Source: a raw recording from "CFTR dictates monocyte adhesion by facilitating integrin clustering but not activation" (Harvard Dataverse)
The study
The authors ask how the chloride channel CFTR, mutated in cystic fibrosis, affects monocyte adhesion through integrins. Flow-chamber recordings were made on three days, with or without the chemokine CCL2 and with 0, 10 or 50 uM CFTR inhibitor.

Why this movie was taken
It is one of many fields recorded to compare monocyte behaviour under flow between conditions. This one has CCL2 and 50 uM CFTR inhibitor (compound and timing not recorded), experiment of 2022-09-15. 'Adherence' names the assay, not each cell's behaviour. The paper describes a chamber coated with P-selectin and ICAM-1. Cell source for this assay is not recorded; other folders use human blood monocytes. Single greyscale panel, transmitted light with DIC-like relief; no fluorescence, so integrins are not visible. The dark band at the bottom appears to be the channel wall. Flow is inferred to run right to left. 512 x 512 px, about 0.97 um per pixel (inferred). All 30 raw frames, 0.1 s apart, 0 to 2.9 s (frame rate inferred); no registration or shading correction. Shear stress and time since perfusion began are unknown; no addition during the movie is recorded. Cell density varies between fields.

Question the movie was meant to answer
With CCL2 and 50 uM CFTR inhibitor, how do individual monocytes behave on the coated surface under flow over about 3 s?

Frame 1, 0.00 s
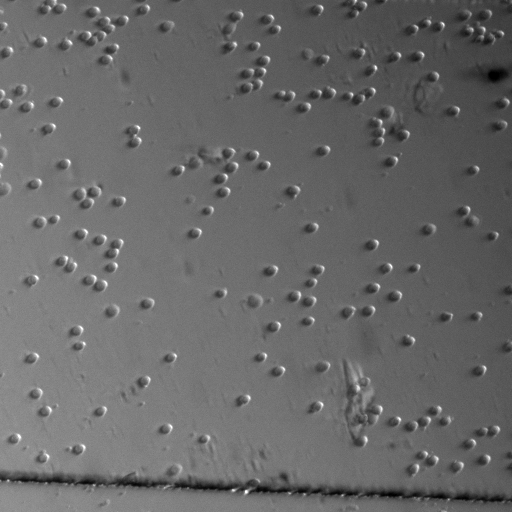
Monocytes leaving the blood first tether and roll as PSGL-1 on their microvilli forms brief bonds with P-selectin. Chemokine then stops them: in other work, CCL2 acting through CCR2 drives inside-out signalling that shifts β2 integrins such as LFA-1 into a high-affinity state and clusters them, and these bind ICAM-1 firmly enough to resist shear. In monocytes lacking CFTR, clustering rather than activation was reported to fail (PMC13685610). The chamber rebuilds this sequence with P-selectin and ICAM-1 in place of endothelium. The experiment asks whether blocking CFTR, here with 50 µM inhibitor in the presence of CCL2, changes how the cells progress from capture to arrest. Integrins are invisible, so their state can only be inferred from how each cell moves.

Well over a hundred cells already populate the surface, so capture or settling preceded the recording. Most are compact and round, roughly 12 µm across, without obvious spreading, which fits rolling, early arrest or simple settling. Many sit in pairs, short strings and clusters; captured leukocytes can recruit others from flow, but these groups could equally have arrived as aggregates. A few larger, blurred cells may be flattened or lie at another height; whether they are bound is not yet known. One still frame cannot separate rolling from arrested cells; displacement along the inferred flow over the next seconds will.

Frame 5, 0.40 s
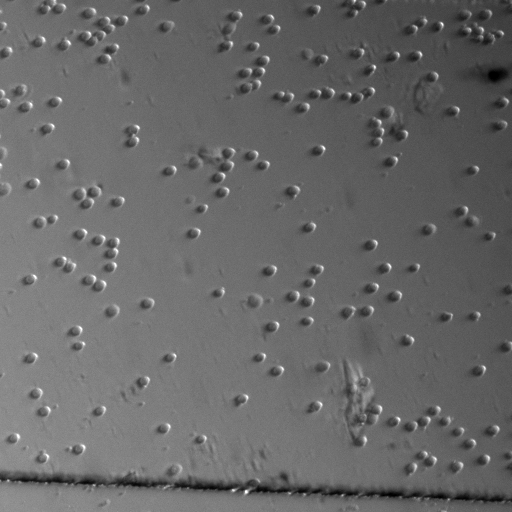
Most of the monocytes are held by adhesion that is slipping slowly rather than locked. Against the fixed wall and debris, many creep about 1 µm along the inferred flow in 0.4 s, roughly 2 to 4 µm/s, as expected for rolling on P-selectin: PSGL-1 bonds break at the cell's trailing side while new ones form ahead. Others stay in place within measurement error, perhaps arrested or between steps. Several blurred, larger cells also hold still, so they are probably attached, possibly flattened or on another surface.

A few cells advance in jumps. Two near the centre barely move, skip about 6 to 8 µm mostly between 0.1 and 0.3 s, then pause again. One near the wall leaves its neighbour and lands about 23 µm downstream, nearly all of it between 0.2 and 0.3 s. Probably a critical tether fails, shear carries the cell forward, and new bonds catch it; in neutrophils rolling on P-selectin, each tether break gives such a forward microjump (PMC4928115). Neither the slow nor the jumping motion reveals whether CFTR inhibition limits integrin function without a control.

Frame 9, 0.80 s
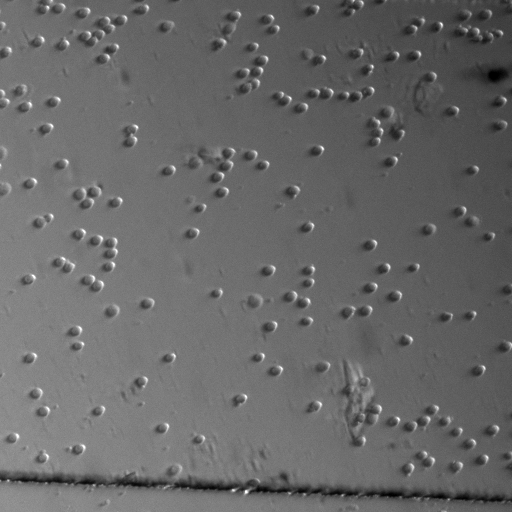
Most monocytes keep slipping slowly downstream, about 1 to 1.5 µm in 0.4 s, or 3 to 4 µm/s. This continues the rolling seen earlier and is probably still carried by PSGL-1 and P-selectin. Scattered among them, several compact round cells stay fixed within measurement error, including some beside movers. Because neighbours under similar flow behave differently, the number or strength of each cell's bonds probably sets its speed more than local shear does. Integrin-mediated arrest is plausible for the still cells, but 0.8 s cannot exclude a long pause.

One monocyte right of centre barely moves until 0.6 s, then slides about 8 µm by 0.8 s, near 40 µm/s, stopping closer to its neighbour. Another, near the side opposite the wall, advances about 7 µm away from an attached blurred cell. Elsewhere a small monocyte closes on a stationary one. Unequal speeds can therefore help build the pairs and strings, without requiring recruitment from flow.

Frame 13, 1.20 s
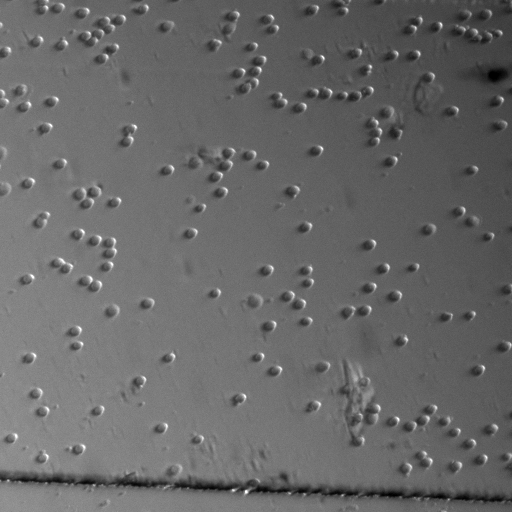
Rolling monocytes are now running into slower neighbours and edging around them. A small cell in the part of the field farthest downstream reaches a stationary one and, mostly between 1.0 and 1.1 s, moves about 4 µm forward and slightly sideways along its flank. In a pair above centre, the upstream cell advances about 4 µm while its partner covers about 2 µm, and it swings to the partner's side. In the fork of cells nearer the wall, one gains about 5 µm on its slower neighbour and also drifts sideways. Contact therefore does not lock these cells together. Probably shear keeps pushing the trailing cell while its P-selectin bonds turn over, and the slower cell obstructs it.

Elsewhere most cells still creep 1–2 µm. A compact triplet and several single cells again hold still, now through 1.2 s, which makes arrest somewhat more plausible for them. Capture is not automatic: a faint streak, probably a cell in free flow, crosses nearly the whole field between 1.1 and 1.2 s, at roughly 2 mm/s, without being caught. No clear new capture or detachment occurs within the field.

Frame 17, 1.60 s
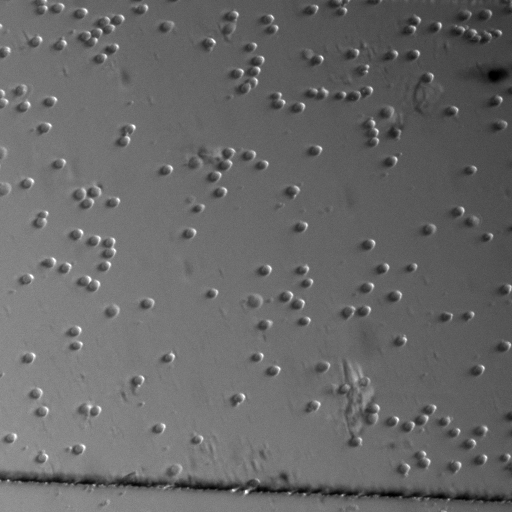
Adhesion now fails outright for one monocyte, and almost certainly the same cell is caught again far downstream. It slides about 3–4 µm over the debris patch nearer the wall, lets go during 1.40 s, and leaves a faint streak that continues along the flow line through 1.50 s toward a slowly creeping monocyte about 250 µm away. At 1.60 s a knobbly cell, like the one that left, lies just ahead of that monocyte, which lurched about 2 µm as it arrived. Free shear thus carried the cell at roughly 2 mm/s, several hundred times the creeping speed, so even bonds that slip remove nearly all the motion. Collision with the attached cell probably slowed it enough for bonds to form; in other work, bystander monocytes also tether to adherent leukocytes through L-selectin and PSGL-1 (PMC6527602).

A second cell streaks in from upstream at 1.50 s and is a faint image at the debris at 1.60 s.

Elsewhere rolling continues in steps. One cell near the wall skips about 9 µm by 1.30 s and then nearly halts; the downstream member of a pair leaps about 7–8 µm mostly between 1.30 and 1.40 s, leaving its partner behind. Two others gain 4 µm while adjacent cells barely move, again suggesting bonds to the surface outweigh cell–cell contact. The triplet stays fixed through 1.60 s, strengthening the case for arrest without revealing integrin state.

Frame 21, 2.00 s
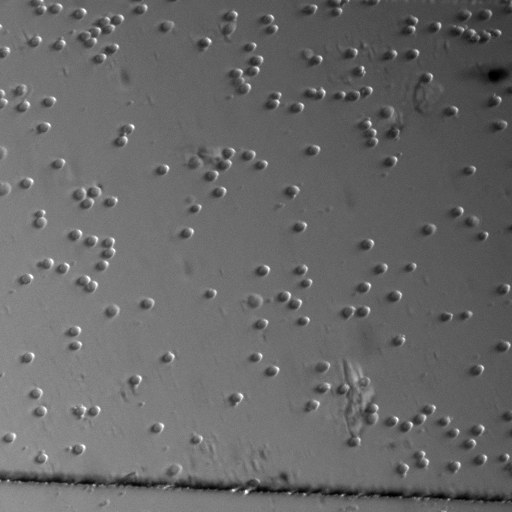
Capture from flow is now completed beside the debris. The free cell that was only a faint image there at 1.60 s is sharp by 1.70 s, just downstream of a monocyte at the debris edge and touching it, while the cells already on the patch keep their places. It remains through 2.00 s, slipping about 5–6 µm, as expected if a few P-selectin–PSGL-1 bonds caught it. Its path bent around that neighbour before it stopped, so the attached cell, or the disturbed flow around it and the debris, probably helped. The far-downstream arrival of 1.60 s is also held rather than passing: it stays just ahead of the same creeping cell and slows, advancing about 5 µm. Both captures therefore happened against attached cells.

In the string above centre, one monocyte barely moves until 1.90 s, then jumps about 12 µm past its neighbour by 2.00 s, where it still looks blurred and so is probably still moving. Probably its tethers failed and new bonds are taking the load. The compact triplet still holds. Capture therefore works in these cells despite the inhibitor, but capture needs only selectin, so it says little about integrin activation or clustering.

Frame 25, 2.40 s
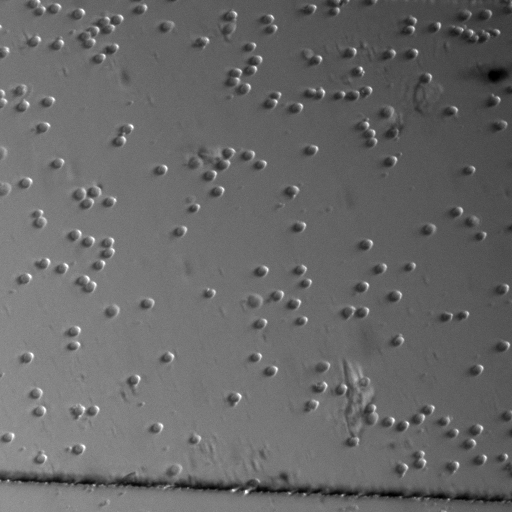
Most monocytes remain in the slow-rolling state, gaining about 1–2 µm in 0.4 s, while a minority keep advancing by abrupt slips. A single cell left of centre holds until 2.20 s, appears smeared at 2.30 s and is recaught by 2.40 s about 6 µm downstream. Another right beside centre pulls 5–6 µm away from its slower neighbour, mostly between 2.20 and 2.30 s. Both restarts fit failure of a load-bearing tether, probably PSGL-1–P-selectin, followed by rebinding.

The monocyte that leapt within the string above centre is now sharp but slips another 5 µm in uneven steps, while the neighbour it passed gains only about 1 µm. Its new hold therefore seems weaker than the neighbour's, probably because few bonds have formed yet.

The cells just downstream of the debris stay held, so the recent capture has lasted. The compact triplet has not moved since the start while an adjacent cell creeps on. That favours firm adhesion there, but cannot distinguish active integrins from strong selectin or nonspecific binding. No clear new capture or loss occurs.

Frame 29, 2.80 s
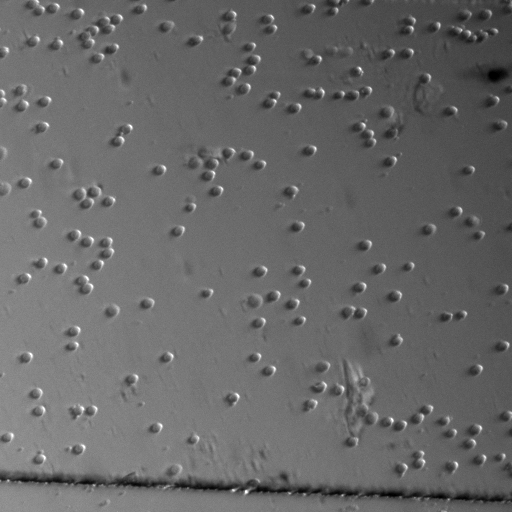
Failure and recapture of one monocyte now fall within a single frame. Upstream of the attached blurred cell on the side opposite the wall, a cell holds through 2.70 s. At 2.80 s it appears as two faint images about 15 µm apart, one close to where it was and one farther downstream. It was therefore held for part of the exposure, released, and held again before the exposure ended. The transit itself took well under 0.1 s, so shear moved it much faster than 150 µm/s once its load-bearing bonds let go. New bonds, probably PSGL-1–P-selectin, caught it about one cell diameter on.

Other slips are also braked. A monocyte on the central debris moves about 10 µm, mostly between 2.60 and 2.70 s, and then holds beside another cell. Near the wall, a cell at the debris edge slides about 6–7 µm onto the debris by 2.80 s, while others on the patch stay fixed, so debris holds some cells and not others.

Most cells still creep 1–2 µm, while the compact triplet has not moved in 2.8 s. Slow rolling, abrupt slips and apparent firm adhesion thus coexist under the inhibitor; only comparison with control fields could show whether CFTR block altered that balance.

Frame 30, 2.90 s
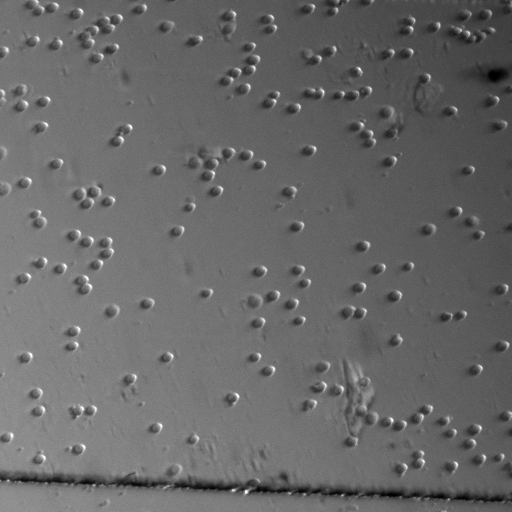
The monocyte that slipped at 2.80 s is now firmly held at its new site. It is a single sharp, compact cell about 1 µm from the downstream image of the previous frame, upstream of and nearly touching the cell beside the attached blurred one. So the release was a slip of about 15–17 µm, not a loss, and shear carried the cell for less than 0.1 s. New PSGL-1–P-selectin bonds probably stopped it, although the neighbour may have blocked or slowed it. With no later frame, how long it holds is unknown.

Elsewhere, a few cells slip 2–3 µm in this 0.1 s, including the lead cell of a group right of centre, which edges away from its two companions. Most monocytes barely move, and the compact triplet remains fixed through 2.9 s. Under CCL2 and the inhibitor, these cells show slow rolling, brief failure with recapture, and apparent arrest. Whether CFTR block limits integrin-mediated arrest cannot be judged without control fields.

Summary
Monocytes on this surface move by bonds that continually form and break under shear. In other work, PSGL-1–P-selectin bonds support rolling, and chemokine-activated, clustered β2 integrins binding ICAM-1 produce arrest; neither is visible here. From 0 to 2.9 s most cells crept downstream at about 2–5 µm/s (median near 3), while roughly one in five, including a compact triplet, stayed fixed. Fewer than one in ten advanced in slips of about 5–12 µm, with one covering about 23 µm by 0.4 s, probably when load-bearing tethers failed and new ones caught. One cell left the debris patch at 1.4 s, travelled about 250 µm at roughly 2 mm/s, and was almost certainly the cell held by 1.6 s just ahead of a creeping monocyte. A second cell streaked in from upstream at 1.5 s and was held beside the debris from 1.6–1.7 s. Other probable free-flowing cells crossed the field uncaught. At 2.8 s one monocyte released and was recaught within a single frame, about 15 µm on.

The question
With CCL2 and 50 µM inhibitor, most monocytes roll slowly, a minority stay put, and some slip abruptly and are held again. The movie partly answers the question. The behaviour itself is clear: comparing 0.00 with 2.90 s separates movers from fixed cells, 1.40–1.70 s shows release, free flow and capture, and 2.80–2.90 s shows release and renewed holding. Whether the fixed cells are integrin-arrested is unclear, because 2.9 s is short and selectin or nonspecific binding could hold them. Nor can this field show an inhibitor effect. Slow rolling also prevails in one same-day field with CCL2 alone (movers' median about 2.3 µm/s, a quarter fixed) and in one with neither reagent (about 3 µm/s, a fifth fixed). Among four fields of the present condition the fixed share runs from under a tenth to about two-thirds. Many matched fields at known shear and perfusion time are needed.

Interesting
Both cells captured from flow stopped just past an attached monocyte: one made a creeping cell lurch about 2 µm, the other's path bent around a cell at the debris edge. Collision, disturbed flow, or L-selectin–PSGL-1 tethering between leukocytes, reported for monocytes in other work (PMC6527602), could explain this. The paths are clear; the cause is a guess, and two cases are few. Blocking L-selectin and counting captures beside and away from attached cells would test it.

Rolling cells pass around slower neighbours. A small monocyte far downstream met a fixed cell (0.8 s) and travelled along its flank (about 1.1–2.9 s). Surface bonds probably outweigh cell–cell bonds once cells are rolling. I am confident of the motion, less of the cause. Tracking contact times with PSGL-1 or L-selectin blocked would test this.

Several larger, smoother cells stay fixed throughout while compact cells beside them move. They could be a different subset, flattened cells or damaged cells. Their immobility is clear; their identity is a guess. CD14/CD16 and viability staining, with focal sectioning, would distinguish these.

Slips often end within 0.1–0.2 s, sometimes beside another cell. Fast selectin rebinding, or braking by neighbours and debris, could explain this. The short duration is fairly certain; the mechanism is not. Faster imaging at varied P-selectin density and cell spacing, with ICAM-1 omitted or LFA-1 blocked, would separate these explanations.

